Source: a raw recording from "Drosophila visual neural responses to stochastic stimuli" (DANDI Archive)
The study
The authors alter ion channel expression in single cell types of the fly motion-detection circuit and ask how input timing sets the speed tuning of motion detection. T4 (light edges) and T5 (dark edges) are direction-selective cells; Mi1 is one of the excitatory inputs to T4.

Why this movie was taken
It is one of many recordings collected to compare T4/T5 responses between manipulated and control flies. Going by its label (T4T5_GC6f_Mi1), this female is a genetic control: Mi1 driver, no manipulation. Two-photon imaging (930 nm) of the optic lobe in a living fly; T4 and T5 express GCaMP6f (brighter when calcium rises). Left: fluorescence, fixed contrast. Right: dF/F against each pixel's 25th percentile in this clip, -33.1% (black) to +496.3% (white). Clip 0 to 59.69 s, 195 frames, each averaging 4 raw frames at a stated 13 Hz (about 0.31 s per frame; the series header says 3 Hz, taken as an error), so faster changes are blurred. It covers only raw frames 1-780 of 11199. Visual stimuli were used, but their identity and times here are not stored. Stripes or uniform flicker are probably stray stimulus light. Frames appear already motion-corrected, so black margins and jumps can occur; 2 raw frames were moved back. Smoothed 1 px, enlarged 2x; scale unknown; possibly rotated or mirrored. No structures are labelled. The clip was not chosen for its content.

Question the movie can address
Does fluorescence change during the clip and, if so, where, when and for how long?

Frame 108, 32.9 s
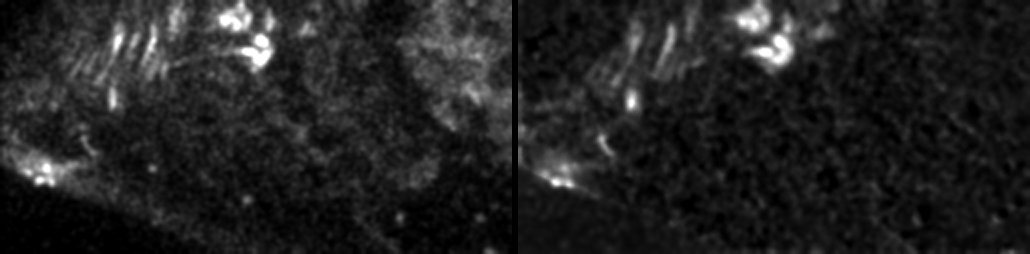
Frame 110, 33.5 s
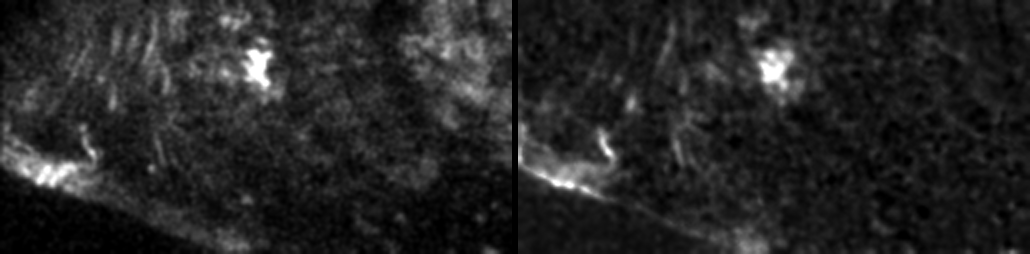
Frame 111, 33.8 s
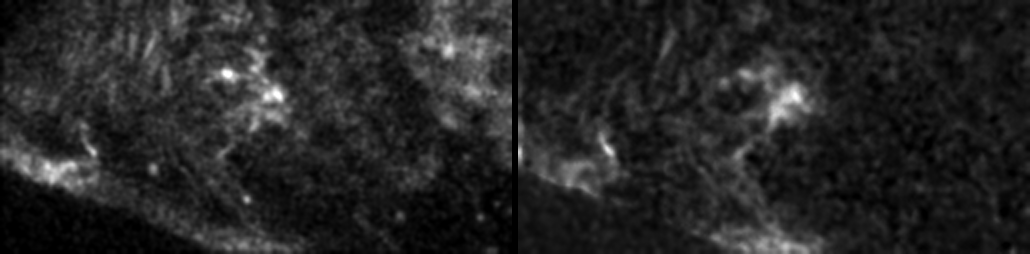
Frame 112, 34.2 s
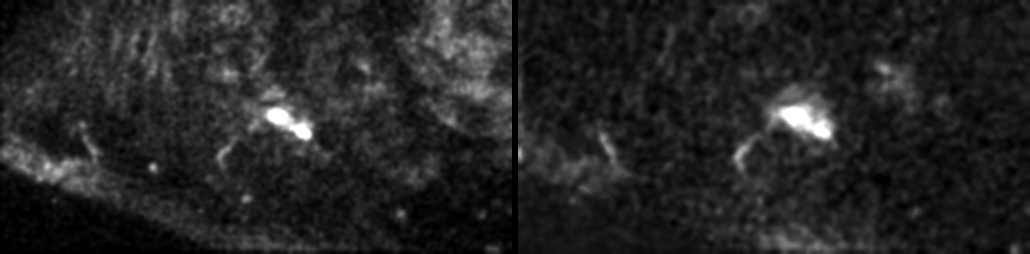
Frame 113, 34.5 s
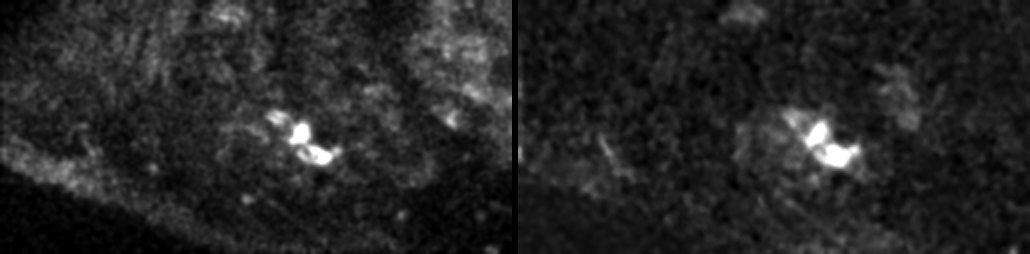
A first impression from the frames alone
The inward strip glows weakly, apparently in reverse order, during the outward bout. At 33.5 to 33.8 s weak beads appear near the site of the 12.6 s cluster. At 34.5 s a dim, netted patch covers much of the footprint of the 12.0 s cluster. The inward-strip sites would therefore light weakly in the opposite order while the neighbouring strip fires strongly. With the 12.6 s arc, this suggests reciprocal weak null-direction calcium rather than fully silent opposite layers, which qualifies my 'almost no overlap'. Passing axons or scattered light from the bright swellings remain possible.

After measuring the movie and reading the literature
Motion strips glow faintly during the opposite sweep
In 2 of 3 fly recordings measured, a strip of motion-detecting nerve endings glowed faintly, and in reverse order, while the strip beside it fired strongly; whether this is a weak response to the wrong direction or signal spilling over from the bright strip is not settled.

T4 and T5 cells end in lobula plate layers, each answering one direction of motion. In this control fly calcium runs strongly along one strip in bout A (frames 37-48) and in the opposite order along its neighbour in bout B (105-115). That these are layers with opposite preferred directions is inferred, because the stimulus is not stored. Bouts at similar times in other flies suggest a shared stimulus programme.

The first reader saw the A strip glow weakly, in reverse order, during bout B. That is confirmed: 8 of 8 pixel groups clear of the B strip brighten by 28-70% dF/F, 0.07-0.26 of their own peak, at 3.0-7.6 SD, with early A sites peaking late in B. The 34.5 s patch matches the 12.0 s cluster (r 0.72). The beads at 33.5-33.8 s are weaker and match slightly later A frames. The B strip does the same in bout A (7 of 7 groups). Of two other movies measured, one control repeats it both ways and one unstable movie is inconclusive on order; three were not measured, so manipulation effects are untested.

The cause is not settled. Any glow that travels with the bright wave must run backwards relative to bout A, so order is no proof of null-direction activity. A halo fitted on the far flank of B predicts the mean A-strip signal (20.4 against 19.7 raw units). A thread crosses the A strip into the B swelling (frames 111-112). The best-responding A pixels are not the best in the weak map, which also does not recur in the second B-direction sweep (r 0.07). Fine texture matches above chance in only 7 of 34 frame tests. Frame averaging, smoothing and depth blur could all feed such a halo.

For a real component: after removing distance and five blur widths, the best match to an opposite-bout frame exceeds quiet-frame controls in 23 of 34 frame tests over two flies, and the glow is reciprocal. I put a genuine null-direction component at about 45%, spill-over alone at 35% and neurites alone at 17%. The amplitude must not be read as null response strength.

If real, it is ordinary. Null-direction T4/T5 calcium is measured routinely, as the ND term of the direction-selectivity index in PMC13211874. Only the travelling, position-matched view would be new. The source paper could not be opened.

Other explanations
1. Spill-over from the bright strip through the axial tail of the excitation spot, tilted or overlapping layers, or motion smear (about 35% as the whole account). For: the outer-flank halo predicts the mean; both flanks are similarly bright at 4-9 px in most frames; reversed order follows automatically from travelling with the bright wave. Against: the match survives blur covariates in 23 of 34 tests; A-side excess at 9-18 px in frames 109, 111 and 115, but not in 113, and the reverse in 108. Lateral scatter of emitted light is unlikely in point-scanning imaging (established knowledge).
2. Neurites of the strongly active cells (about 17% as the whole account; a likely contributor). For: a thread crosses the A strip into the B swelling in frames 111-112. Against: the glow is reciprocal, whereas axons should enter mainly from one side (inference). Not separable from terminals here.
3. Noise or motion alone (about 3%).

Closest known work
Nearest: PMC13211874 (passages opened): peak T4/T5 calcium to bars in eight directions, by lobula plate layer; null-direction peaks enter DSI=(PD-ND)/PD and rise when C2/C3 are blocked. Same: opposite-direction T4/T5 calcium measured. Differs: averaged over cells and trials, no single-sweep view of the neighbouring strip. Left as new: only that the faint signal travels, position-matched, beside the strong wave, and its cause is unsettled.
PMC5582866 (passages opened): null-direction suppression in T4/T5 of all four subtypes, two-pulse stimuli.
PMC7069908 (passages opened): review of layers and narrow T4/T5 tuning.
PMC5047565 (passages opened): layer maps of T4/T5 terminals; null-direction glow not found in passages read.
PMC8371135 (passages opened): T5 null-direction voltage modelling; less close.

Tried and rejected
Against the null-direction reading: footprint test in bout B gives z -0.3 to 1.6 in frames 109-112, then 6-8 in 113-115. Outer-flank halo explains 1.04 of the mean in bout B and 0.74 in bout A, the latter with a small 454 px control region. Pixel amplitude, preferred against weak: main A -0.06, main B 0.15, weaker pair -0.09 and -0.03, rec_15982829 -0.19 and 0.09, rec_15982475 0.14 and 0.23; only the last two exceed their quiet windows. The method does find a match for A against its repeat (0.55) and the same-order sweep (0.38). Weak A-strip map against the other B-direction sweep: 0.07. High-pass texture: 7 of 34 frame tests above 95%; same-direction repeats give 0.58-0.64, the weaker same-order sweep 0.13-0.30. After removing the halo, frame 112 best matches A frame 43, out of sequence, and frames 111 and 115 are not above the 95% level. rec_15982475 order: inconclusive.
Processing: averaging 4 raw frames (0.31 s), 1 px smoothing and imperfect registration could smear the bright strip into its neighbour; a single plane cannot exclude cells above or below; my dF/F was rebuilt from 8-bit, partly saturated frames. These could produce part or all of the mean amplitude, less readily the position-matched pattern. Excerpting leaves one strong sweep B and one full strong sweep A, so no trial average was possible.

